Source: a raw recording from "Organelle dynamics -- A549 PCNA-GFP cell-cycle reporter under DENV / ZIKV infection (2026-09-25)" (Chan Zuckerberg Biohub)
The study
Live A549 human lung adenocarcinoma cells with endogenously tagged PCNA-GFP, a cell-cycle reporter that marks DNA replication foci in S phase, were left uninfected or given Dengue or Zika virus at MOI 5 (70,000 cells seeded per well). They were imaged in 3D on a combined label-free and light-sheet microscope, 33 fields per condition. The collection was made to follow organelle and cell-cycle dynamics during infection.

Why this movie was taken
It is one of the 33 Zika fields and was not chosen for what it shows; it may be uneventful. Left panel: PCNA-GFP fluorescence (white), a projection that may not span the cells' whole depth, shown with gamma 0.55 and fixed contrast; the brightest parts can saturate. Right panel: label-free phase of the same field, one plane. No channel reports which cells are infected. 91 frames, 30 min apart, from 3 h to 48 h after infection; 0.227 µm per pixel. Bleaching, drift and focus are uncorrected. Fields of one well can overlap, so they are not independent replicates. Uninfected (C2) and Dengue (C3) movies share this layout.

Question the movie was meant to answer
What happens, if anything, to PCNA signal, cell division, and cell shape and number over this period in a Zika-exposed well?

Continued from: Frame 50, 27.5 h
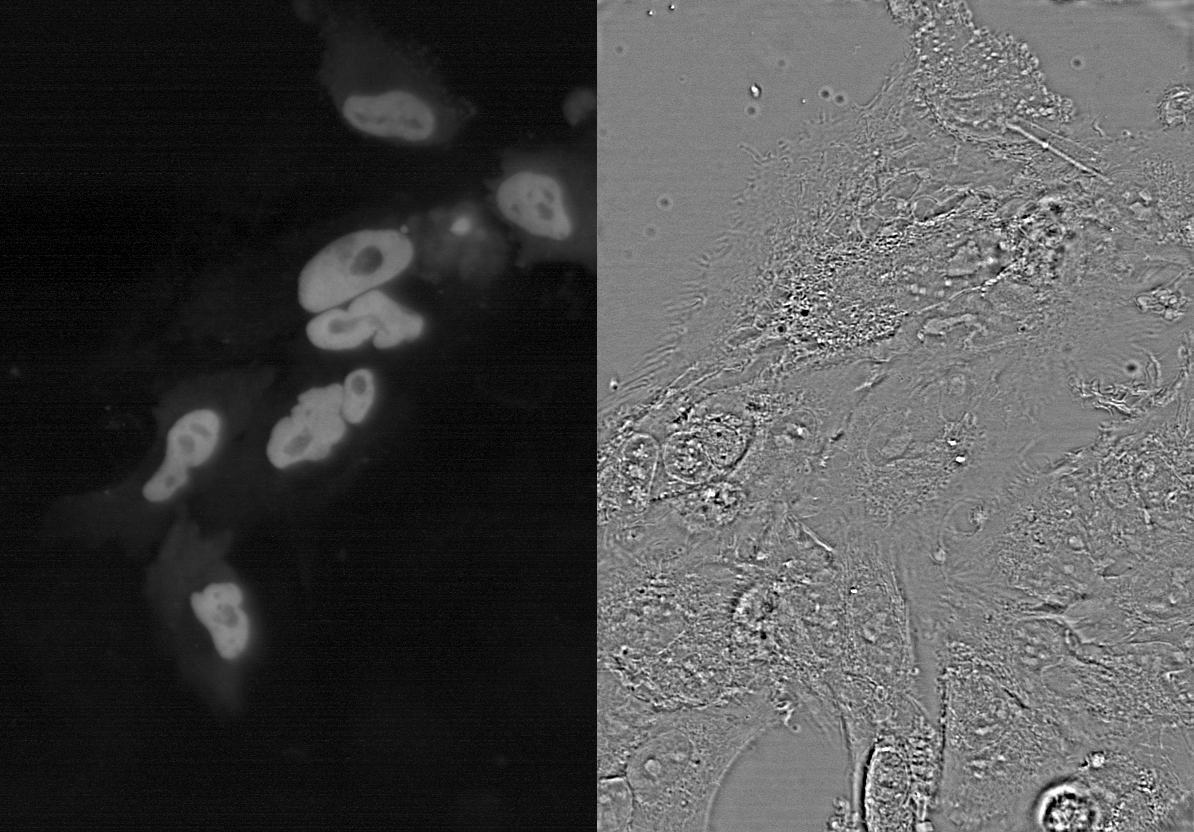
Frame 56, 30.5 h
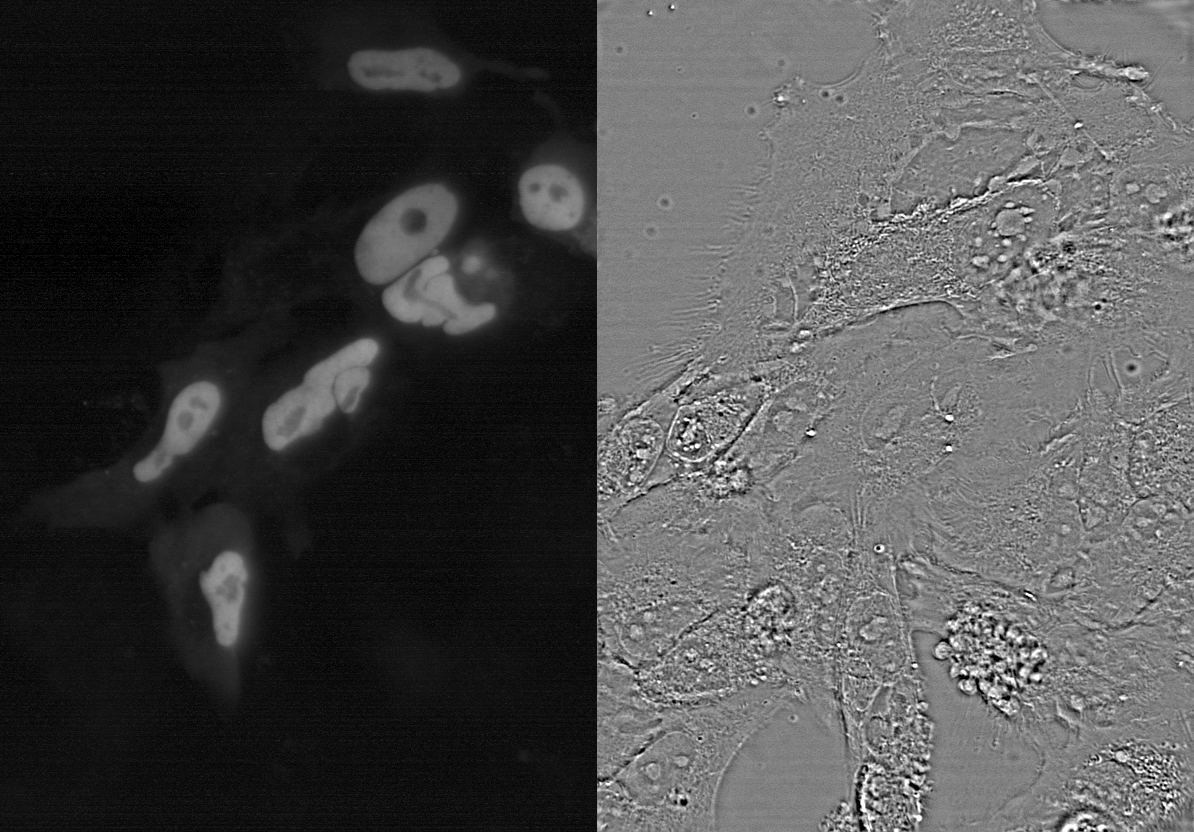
The nearer lobed pair continues to remodel its nuclei without starting detectable DNA replication. In one nucleus, the nearly pinched-off lobe curls and folds back against the main body, while a new lobe pushes out by 29.5 h and lengthens by 30.5 h. The other becomes more deeply folded beside the first corpse. Cytoskeletal forces on a pliable envelope, perhaps with low lamin support, could do this; no cause is visible. Both pairs remain without foci 26.5 h after the first observed division.

The upper spread cell's nucleus moves toward the corpse, while the corpse's PCNA halo contracts into a rounder body against the lobed nucleus. Their separate movements weaken my earlier suggestion of co-movement, and engulfment remains unresolved.

The recent daughters have settled into interphase, with smooth PCNA and clear nucleoli, consistent with G1. The upper one crawls away, drawing out a thin PCNA-containing tail.

A PCNA-poor cell contracted by 30.0 h and became a tight blebbed cluster by 30.5 h. Apoptosis is likely, but mitotic exit has looked similar here, and Zika cannot be assigned.

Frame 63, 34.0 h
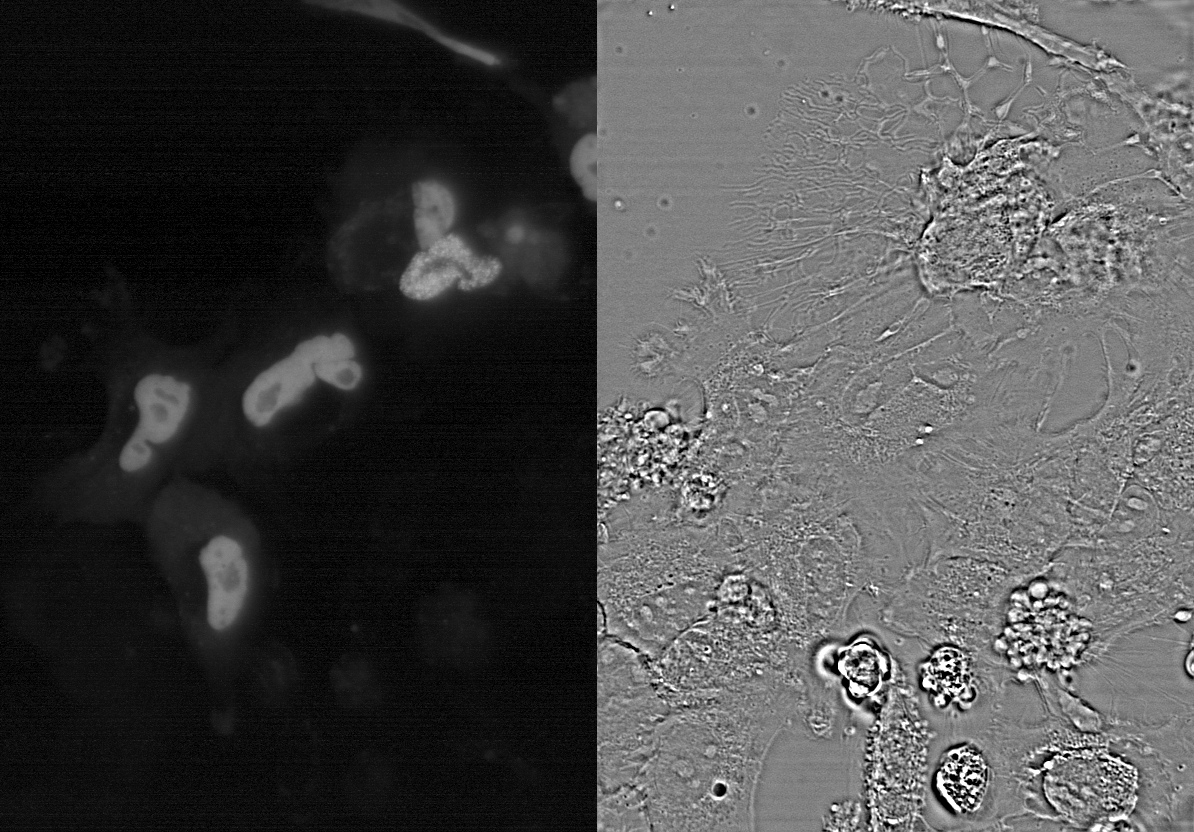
One daughter of the 3.5 h division has at last entered S phase. Its folded nucleus, beside the first corpse, was smooth at 31.0 h but filled with PCNA foci by 31.5 h, and these persist, now finer, at 34.0 h. Its G1 therefore lasted about 28 h, long rather than permanently arrested; uninfected daughters ranged widely, from about 8 h to a similar 28 h. Its sister and the farther pair still lack foci.

The upper spread cell probably begins apoptosis without ever showing foci. Flat at 33.5 h, it has contracted by 34.0 h into a crumpled mass, leaving branched retraction fibres. Some PCNA is now cytoplasmic, but a small, creased nucleus remains, making mitosis unlikely. At the same moment the upper daughter of the later division is drawn out into a thin strand, nucleus included; it may be pulled by its collapsing neighbour or contracting itself.

Deaths among PCNA-poor cells also appear to accumulate. The cluster from 30.5 h became two blebbed bodies by 31.0 h, division or fragmentation, and neither respread, favouring death. Another cell erupted at 32.0 h and compacted, and new blebbed clusters appear by 34.0 h. Zika-infected A549 cells elsewhere begin rounding from about 24 h (PMC9431523), but light stress or background death could contribute.

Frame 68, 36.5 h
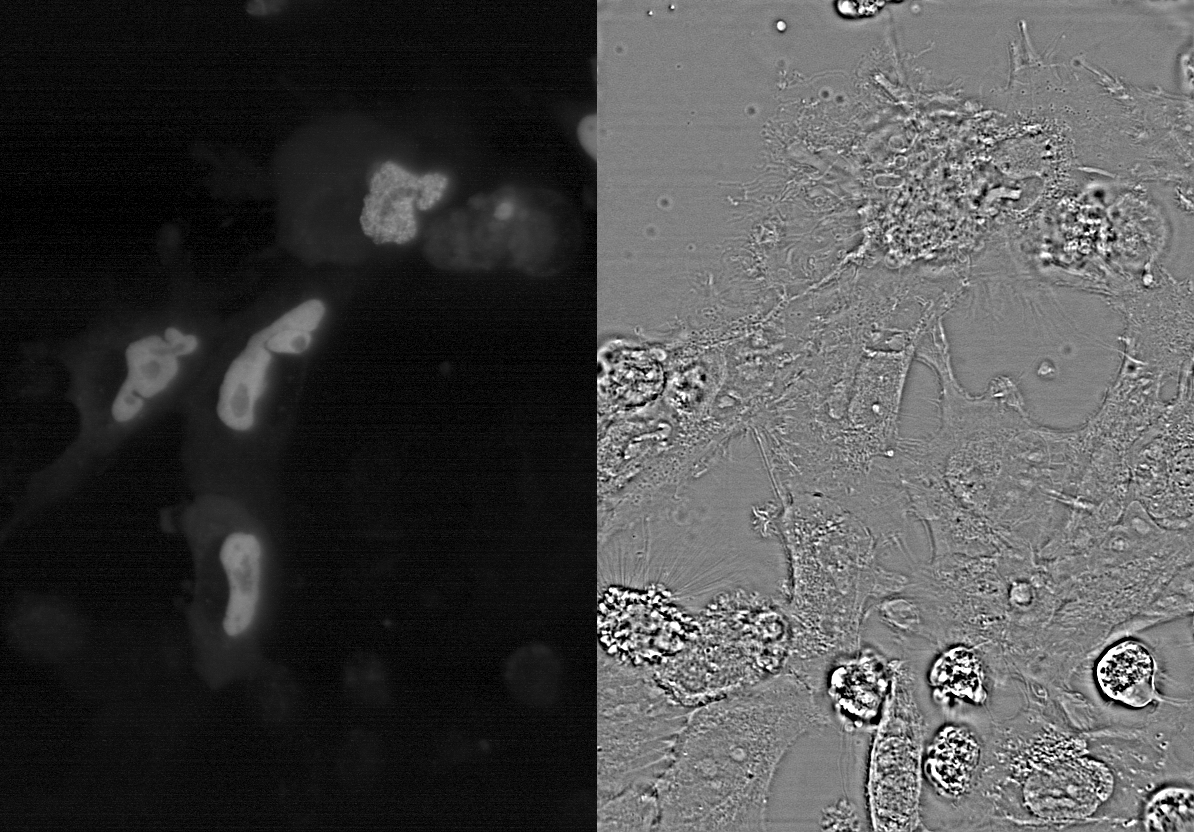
The upper spread cell has gone from collapse to nuclear breakdown, strengthening apoptosis. Its creased nucleus rounded and dimmed through 35.5 h and was no longer visible by 36.0 h; by 36.5 h a dilute PCNA haze fills a broad, pale swelling there. That fits leakage through a failing nuclear envelope and echoes the first corpse's ballooning, although the nucleus may also have moved out of focus.

Next to it, the late S-phase cell keeps copying its DNA, with foci still dense 5 h after I first saw them. Its sister, now about 33 h after their shared division, and the farther pair remain without foci, while one of the farther pair pushes out and curls a new nuclear lobe.

Deaths among PCNA-poor cells continue. The largest blebbed cluster compacted by 35.0 h and is a smooth sphere by 36.5 h, repeating the first death's sequence. At the left, cells abruptly contracted with blebs by 36.0 h, opening a gap; their fate is unsettled. At this age three uninfected fields are near-continuous sheets with only isolated corpses, so the same illumination alone explains this loss poorly and Zika cytopathy becomes more likely, though no marker shows which cells are infected.

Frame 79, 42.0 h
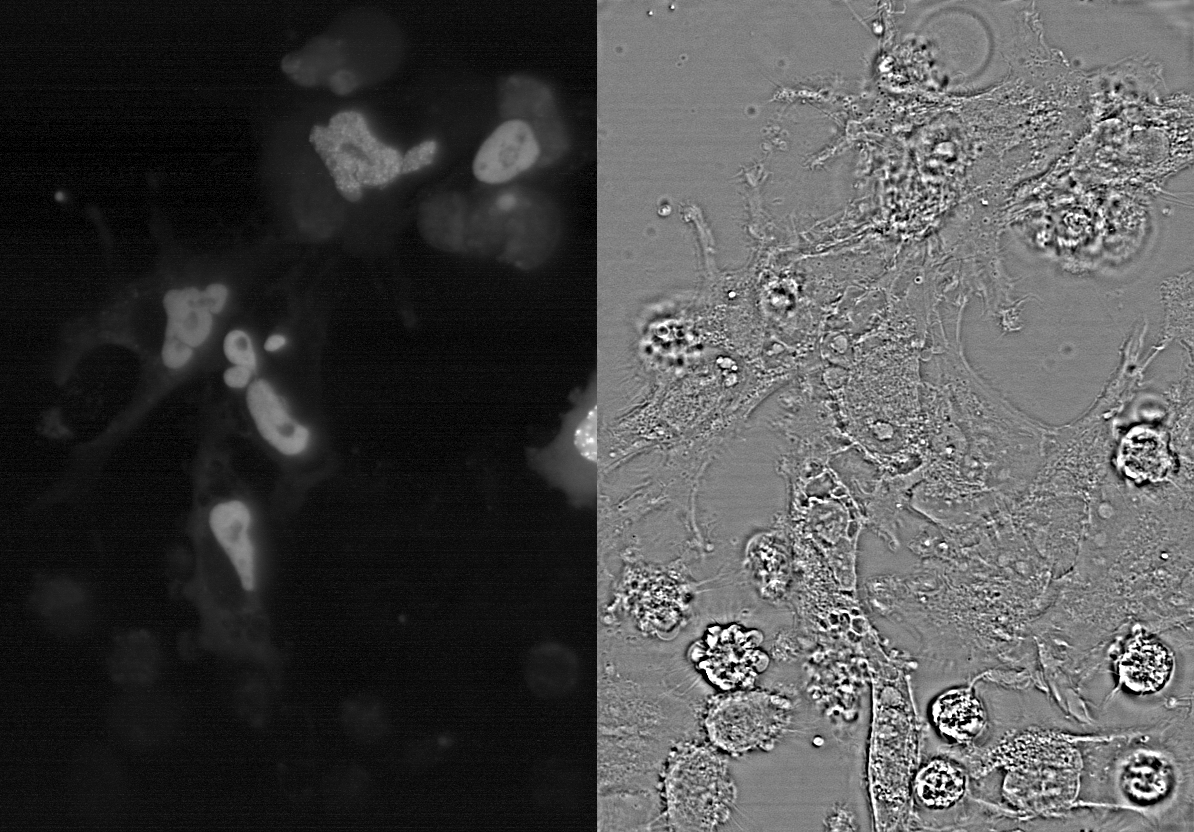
Nuclei in this field are now losing their shape in living interphase cells. The lobed, focus-free nucleus of the S-phase cell's sister narrowed at its waist by 38.5–39.0 h. Its upper part then split into beads, with one small piece apparently free by 41.0 h. PCNA stays inside every piece, so envelopes look largely sealed; mechanical pinching or early apoptotic fragmentation could explain it, and thin bridges may be unresolved. The S-phase nucleus also stretched out a nearly detached lobe, which then drew back. Foci fill both parts 10.5 h after I first saw them, so replication continues throughout.

In the lowest PCNA-positive cell, clear vacuoles that exclude PCNA appear at one end from 37.5 h and lie at both ends of its narrowing nucleus by 42.0 h. Zika is known to cause ER-derived vacuolation before death (PMC6971992), but stress can too.

Most PCNA-poor cells that blebbed stay rounded, and a flat cell at the left erupted and compacted from 41.0 h, favouring death. Division has not stopped, however: another flat PCNA-poor cell rounded smoothly on retraction fibres at 41.5 h, its PCNA dispersed, and was two flattening cells by 42.0 h. Two more ballooned corpses with dilute PCNA drift in at the top. A cell entering at the right carries large bright clusters, most like late S.

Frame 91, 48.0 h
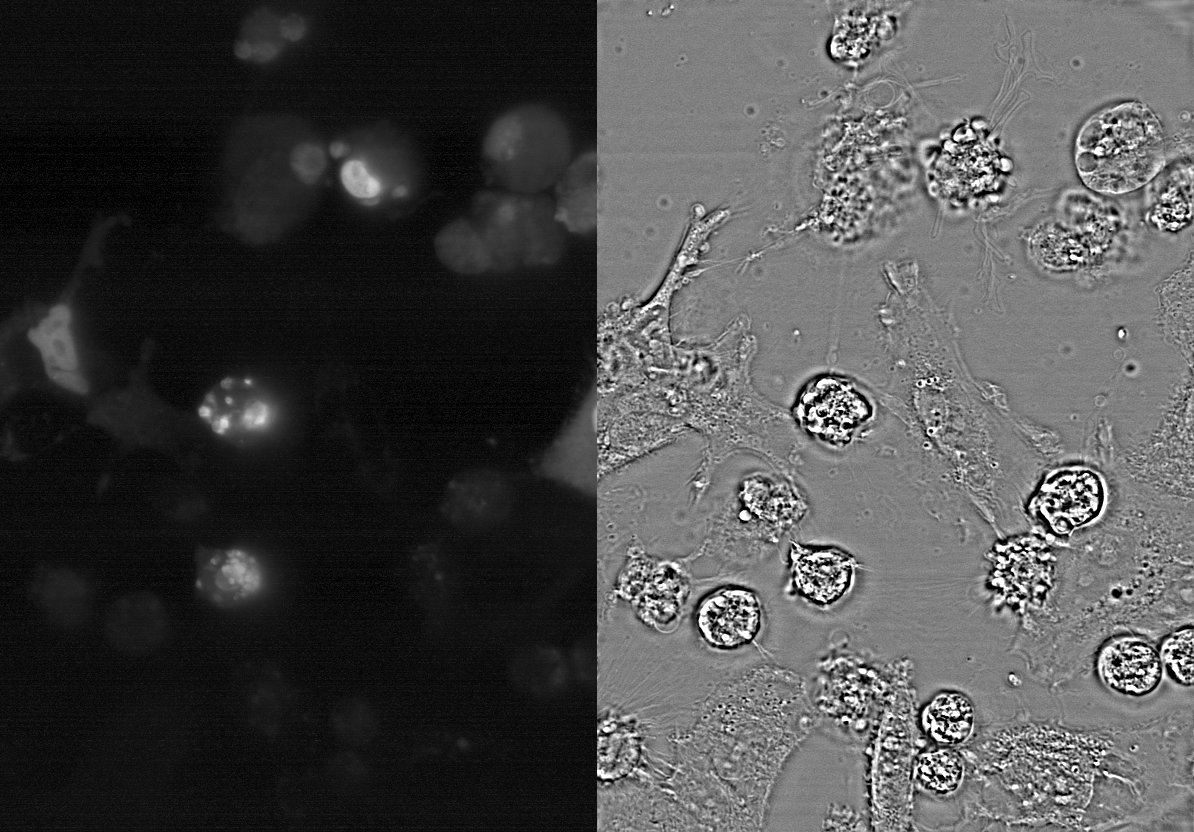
Death now sweeps through most of the PCNA-positive cells, four collapsing within about two hours. The S-phase cell dies while still replicating: foci filled its nucleus at 43.0 h, but by 43.5 h it had crumpled, and by 44.0 h PCNA was packed into a small bright mass inside a rounded cell. Mitosis would have dispersed it. By 44.5 h the neighbouring oval nucleus, probably a daughter of the 25.5 h division, condensed too, and that cell then ballooned as PCNA spread through it, suggesting nuclear leakage.

The cell with the beaded nucleus stayed flat through 44.0 h while its pieces drew closer, so mechanical pinching fits better than the early apoptosis I allowed at 42.0 h. The vacuolated cell below vacuolated more extensively by 44.0 h. Both erupted into blebs by 45.0 h and compacted around many PCNA-bright fragments, strongly suggesting apoptosis.

Cycling persists beside this. The cell at the right edge lost its large clusters between 42.5 and 44.0 h, leaving a smooth, bright nucleus, so it finished S phase, and it is intact at 48.0 h. One lobed, focus-free cell also survives and crawls away, its nucleus creased across, and several flat PCNA-poor cells remain. Three uninfected fields at 48 h are nearly confluent with isolated corpses, which argues against light stress as the main cause; Zika cytopathy is the likeliest explanation, though infection itself is unseen.

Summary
PCNA, the replication clamp, follows these A549 cells through their cycle: smooth in G1/G2, in foci during S, dispersed at mitosis. Cycling continued at first. One cell divided at 3.5 h; one of its lobed daughters entered S at 31.5 h, after a G1 of about 28 h, while the other never showed foci. Another cell replicated from about 6.5 to 21.5 h, passed through a G2 of about 3 h and divided by 25.5 h. A large spread cell gained foci at 10.5 h, lost them by about 13.5 h and collapsed at 15.0 h, the first death, probably apoptosis.

Loss then overtook renewal. The upper spread cell died from 34.0 h, PCNA-poor cells increasingly blebbed and rounded, and vacuoles appeared in one cell from 37.5 h. Four PCNA-positive cells collapsed between about 43 and 45 h, one while still replicating. By 48.0 h, rounded or ballooned corpses lie among a few flat survivors, one of which had just finished S phase.

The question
Largely answered for what happens, less for why. PCNA signal went from ordinary nuclear patterns (3.0 h) through replication foci (11.0, 19.0 h) to condensed fragments and dilute haze in dying cells (48.0 h). The last PCNA-positive division was at 25.5 h, but a PCNA-poor cell still divided at about 41.5–42.0 h. Cells went from spread and migratory to mostly rounded, blebbed or ballooned. Attached, spread cells clearly decreased late, though migration across the field edge prevents a true count. Three uninfected fields under the same imaging instead grew to near confluence by 48 h, still replicating and dividing, with only isolated corpses; another Zika field from this well and a Dengue field showed similar late death. Light stress alone is therefore an unlikely cause, and cytopathy fits the rounding reported from about 24 h in Zika-infected A549 cells (PMC9431523). With one well per condition and no infection marker, it cannot be assigned to any single cell.

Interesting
1. S-phase length looks normal, but S-phase fate may not. The completed S phase of about 15–16 h matches uninfected cells (about 15–18 h in those followed), so it gives no sign of slowed replication. One cell, however, lost its foci after only about 3 h and died, and another died with foci present after 12 h. High confidence in the timings, low in a viral cause from two cells. Score aborted S phases across the three wells, with viral-antigen and γH2AX staining.

2. Lobed nuclei pinched and stretched, yet one kept replicating in both parts of a nearly divided nucleus. Soft lamina or cytoskeletal force could explain this. High confidence in the deformation; Zika is unlikely to have started the lobing, because one pair was lobed at 3.0 h and uninfected daughters are often lobed too. Image lamin A/C and actin or microtubules, then perturb contractility.

3. Dying cells often blebbed, rested as spheres, then ballooned, with PCNA leaving the nucleus before the balloons were lost; in the first death the balloons held PCNA from 18.5 to about 23.5 h. This suggests the nuclear envelope fails hours before the plasma membrane, as in apoptosis with secondary necrosis. Vacuolation before some deaths could instead point to the paraptosis-like death described for Zika (PMC6971992). Moderate confidence, from a few cells. Add caspase-3/7 and membrane-impermeant dyes, with and without caspase inhibitor.

